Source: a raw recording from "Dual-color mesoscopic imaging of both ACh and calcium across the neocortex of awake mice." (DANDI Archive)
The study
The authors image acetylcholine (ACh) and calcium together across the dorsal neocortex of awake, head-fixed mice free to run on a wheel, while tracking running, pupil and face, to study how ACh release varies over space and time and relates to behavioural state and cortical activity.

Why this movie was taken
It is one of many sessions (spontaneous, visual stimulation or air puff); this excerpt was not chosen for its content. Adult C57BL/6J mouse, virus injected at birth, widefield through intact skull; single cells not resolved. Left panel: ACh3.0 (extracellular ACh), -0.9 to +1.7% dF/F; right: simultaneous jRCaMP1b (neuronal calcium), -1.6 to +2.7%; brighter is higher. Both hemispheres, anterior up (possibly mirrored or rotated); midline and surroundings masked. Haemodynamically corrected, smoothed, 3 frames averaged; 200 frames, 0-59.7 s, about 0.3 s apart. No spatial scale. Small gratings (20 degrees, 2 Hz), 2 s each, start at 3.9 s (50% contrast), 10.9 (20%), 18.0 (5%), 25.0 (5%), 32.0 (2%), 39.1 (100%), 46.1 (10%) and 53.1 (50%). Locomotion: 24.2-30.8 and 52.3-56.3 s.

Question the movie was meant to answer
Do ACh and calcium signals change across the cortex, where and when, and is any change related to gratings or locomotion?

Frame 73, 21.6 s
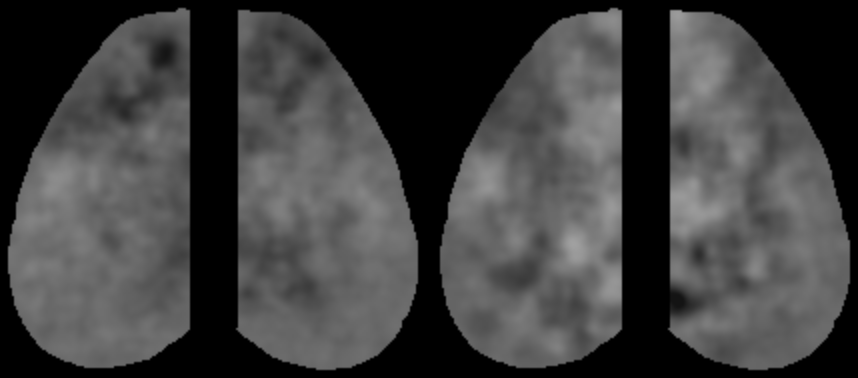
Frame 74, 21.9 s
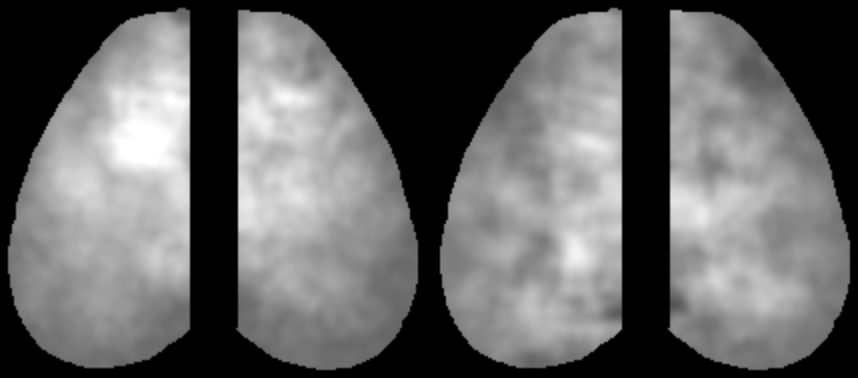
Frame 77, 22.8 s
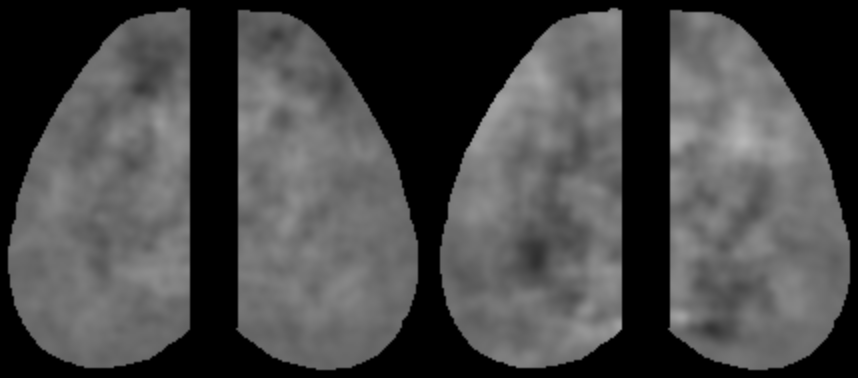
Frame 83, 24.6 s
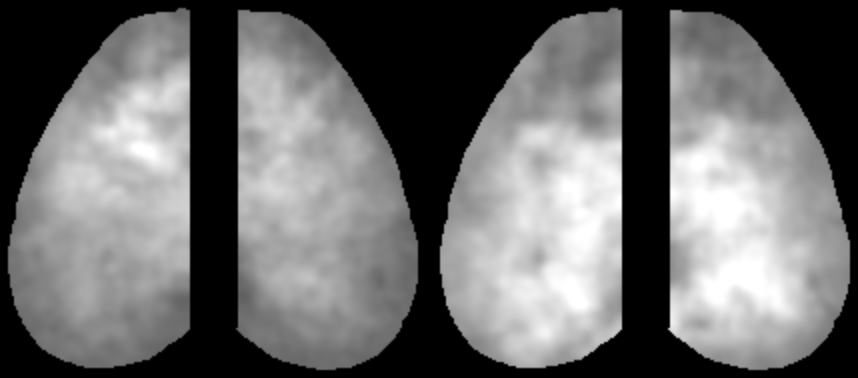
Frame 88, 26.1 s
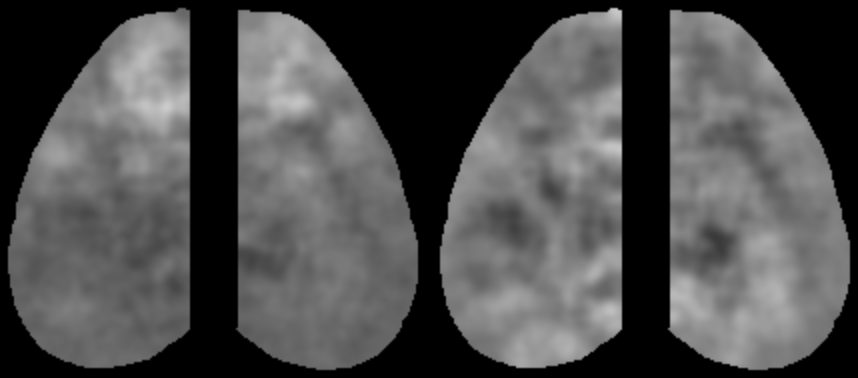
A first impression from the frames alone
Frontal calcium rises while frontal ACh is low, and a cholinergic pulse follows within about 1.5 s. Seen in frames and notes: frontal calcium is raised at 20.4 s and 39.6 s over similar frontal and anterior-lateral territory on both sides, while central and posterior calcium and frontal ACh are low. Large ACh pulses follow at 21.9 s and 39.9 s. The notes record a weaker earlier case, with frontal calcium at 7.2 s and an ACh pulse at 8.4 s. A frontal flash also accompanies a brief ACh flash at 51.6 s, before the 52.5 s surge. The notes treat these as calcium without ACh, not as a possible lead. Established knowledge: prefrontal cortex projects to basal forebrain. Inference: frontal cortex may help trigger the volley, or a face or mouth movement may drive both. Against it, the 12.9, 46.8 and 49.2 s pulses have no clear frontal lead, and the lag varies from 0.3 to 1.5 s.

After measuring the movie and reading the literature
Frontal calcium flashes before acetylcholine pulses: suggestive only
Brief calcium brightenings biased to the front of the mouse cortex come shortly before 3 of 10 acetylcholine pulses in this movie and 15 of 45 large pulses in six movies, more often than expected for one range of thresholds but not others, so a loose association is possible and a frontal trigger is not shown.

The tests that would decide cause (facial-movement regression, the control channel, whole sessions, silencing) could not be run, so any trigger by frontal cortex is untested.

The flashes are real in the pixels. At 20.4 and 39.6 s frontal calcium is about +0.5% on both sides while posterior calcium and frontal ACh are below zero, and ACh jumps of 1.2 to 1.5% follow at 21.9 and 39.9 s. The 7.2 s flash before the 8.4 s pulse is similar; the 51.6 s case is simultaneous, not a lead.

In this movie 3 of 10 ACh onsets follow a strong frontal-dominant event. All 3 of the 3 strongest such events precede a pulse (p 0.06), but only 4 of 8 moderate ones do, where 40% of low-ACh moments are followed by a pulse anyway. Average frontal calcium is low just before pulses and rises with them, and cross-correlation shows no frontal lead. The 20.4 s flash is over before its pulse arrives.

Over six movies, intermediate frontal-dominant events precede large pulses in 15 of 28 cases against 7.6 expected. I first attributed this to the air-puff movie. Removing only pulses driven by the puff or by running contradicts that: 13 of 26 remain against 6.7, family-corrected p 0.004, and 10 of 21 against 5.1 without the main movie. The opposite, posterior-dominant index shows nothing. So an association is not dismissed.

Equally, it is fragile. At a lower event threshold hits equal chance (20 of 60 against 20.0); at a higher one, outside the main movie, 2 of 7 against 2.5. Requiring a lead of at least 0.6 s gives p 0.052, or 0.137 without the main movie; dropping rec_16120115 gives 0.068; frontal calcium alone shows nothing; 30 of 45 large pulses have no lead. A global ACh measure gives p 0.21. Only 2 of 5 other movies show it after correction. One-frame leads cannot be trusted in 0.3 s bins with two different sensors, and a correction residue is possible (fast ACh-calcium correlation 0.40 here, not elsewhere).

The most economical account is that both signals gather around small movements and arousal shifts, with chance contributing. That cholinergic activity rises with whisking and facial movement is known, and anterior M2 is reported active before spontaneous running; that movement acts here is inferred. The nearest opened paper, PMC10238096, reports axonal cholinergic rises at whisking onset but no cortical calcium, so only the order would be new. The source paper could not be read. Whole sessions with facial energy regressed out would settle it.

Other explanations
1. Coincidence and threshold choice: about 0.33, evidence above.
2. Frontal cortex triggers the volley: about 0.08. For: 3/3 strongest events in the main movie, pooled excess, cortex to basal forebrain anatomy (PMC12124396). Against: 7 of 10 main pulses and 30 of 45 large pulses have no such lead; frontal Ca is below average before pulses; flash over before the 21.9 s pulse; variable lag; one rec_16120115 'lead' (14.7 s frame) precedes a puff-evoked pulse.
3. Genuine predictive order without frontal causation (movement preparation): included in the 0.35. Lateral frontal ROIs are weaker (p 0.08 to 0.23) and medial ones mixed (0.014 to 0.13).
4. Correction residue, motion or display processing: about 0.14. For: flashes are smooth and mostly one frame; in the main movie fast fluctuations of frontal ACh and Ca correlate at 0.40. Against: that correlation is 0.03, 0.04, 0.12, -0.25 and -0.39 in the other five movies.
5. Grating-evoked: about 0.10 for the 39.6 s flash alone (0.5 s after a 100% grating). Against as a rule: ACh onsets follow 2 of 8 gratings, 1.6 expected.
Processing: averaging three 0.1 s frames cannot make a 1.5 s lead, but 0.3 s bins and unequal sensor kinetics make one-frame leads (39.9 s; several in rec_16120115 and rec_16120130) uninformative on order. A 60 s excerpt gives few events. Saturation is about 0.08% of pixels; no duplicated frames.

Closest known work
Nearest: PMC10238096 (opened): cholinergic axons across dorsal cortex rise nearly simultaneously with whisking onset. Same: brief cholinergic events tied to behaviour. Differs: no simultaneous cortical calcium. Left as new: only the possible order, frontal-biased calcium before a large frontal ACh pulse.
PMC13251989 (opened): ACh in prefrontal, auditory and visual cortex tracks orofacial movement; no neuronal calcium.
PMC12124396 (opened): reciprocal cortex and basal forebrain cholinergic wiring; anatomy, no timing.
PMC10120783 (opened): anterior M2 calcium rises in the 3 s before spontaneous locomotion; no ACh.
PMC10661869 (source paper): tried, not readable.

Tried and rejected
- Onset-triggered averages, circular-shift null: no pre-pulse rise of F in the main movie; F-P slightly raised 1.2 to 1.5 s before (p 0.05 at two lags, uncorrected).
- Cross-correlation: no frontal lead.
- Threshold grid with family-wise null: F-P p 0.001; control P-F p 0.044, so I first thought the null liberal; P-F falls to 0.115 once driven pulses are removed.
- My earlier reading, that the air puff carried the pooled effect, is rejected: dropping only the driven pulses leaves p 0.004. Dropping that whole movie still weakens it (0.068 to 0.132).
- Leave-one-out, ROI variants, minimum lead: most frontal ROIs retain the excess; lateral ROIs, global ACh and longer leads lose it.
- Pre-pulse F-P minus other low-ACh frames: -0.19 (main), -0.14, +0.54, +0.33, +0.05; mixed sign.
- Frontal Ca alone: null (p 0.56; 0.59).

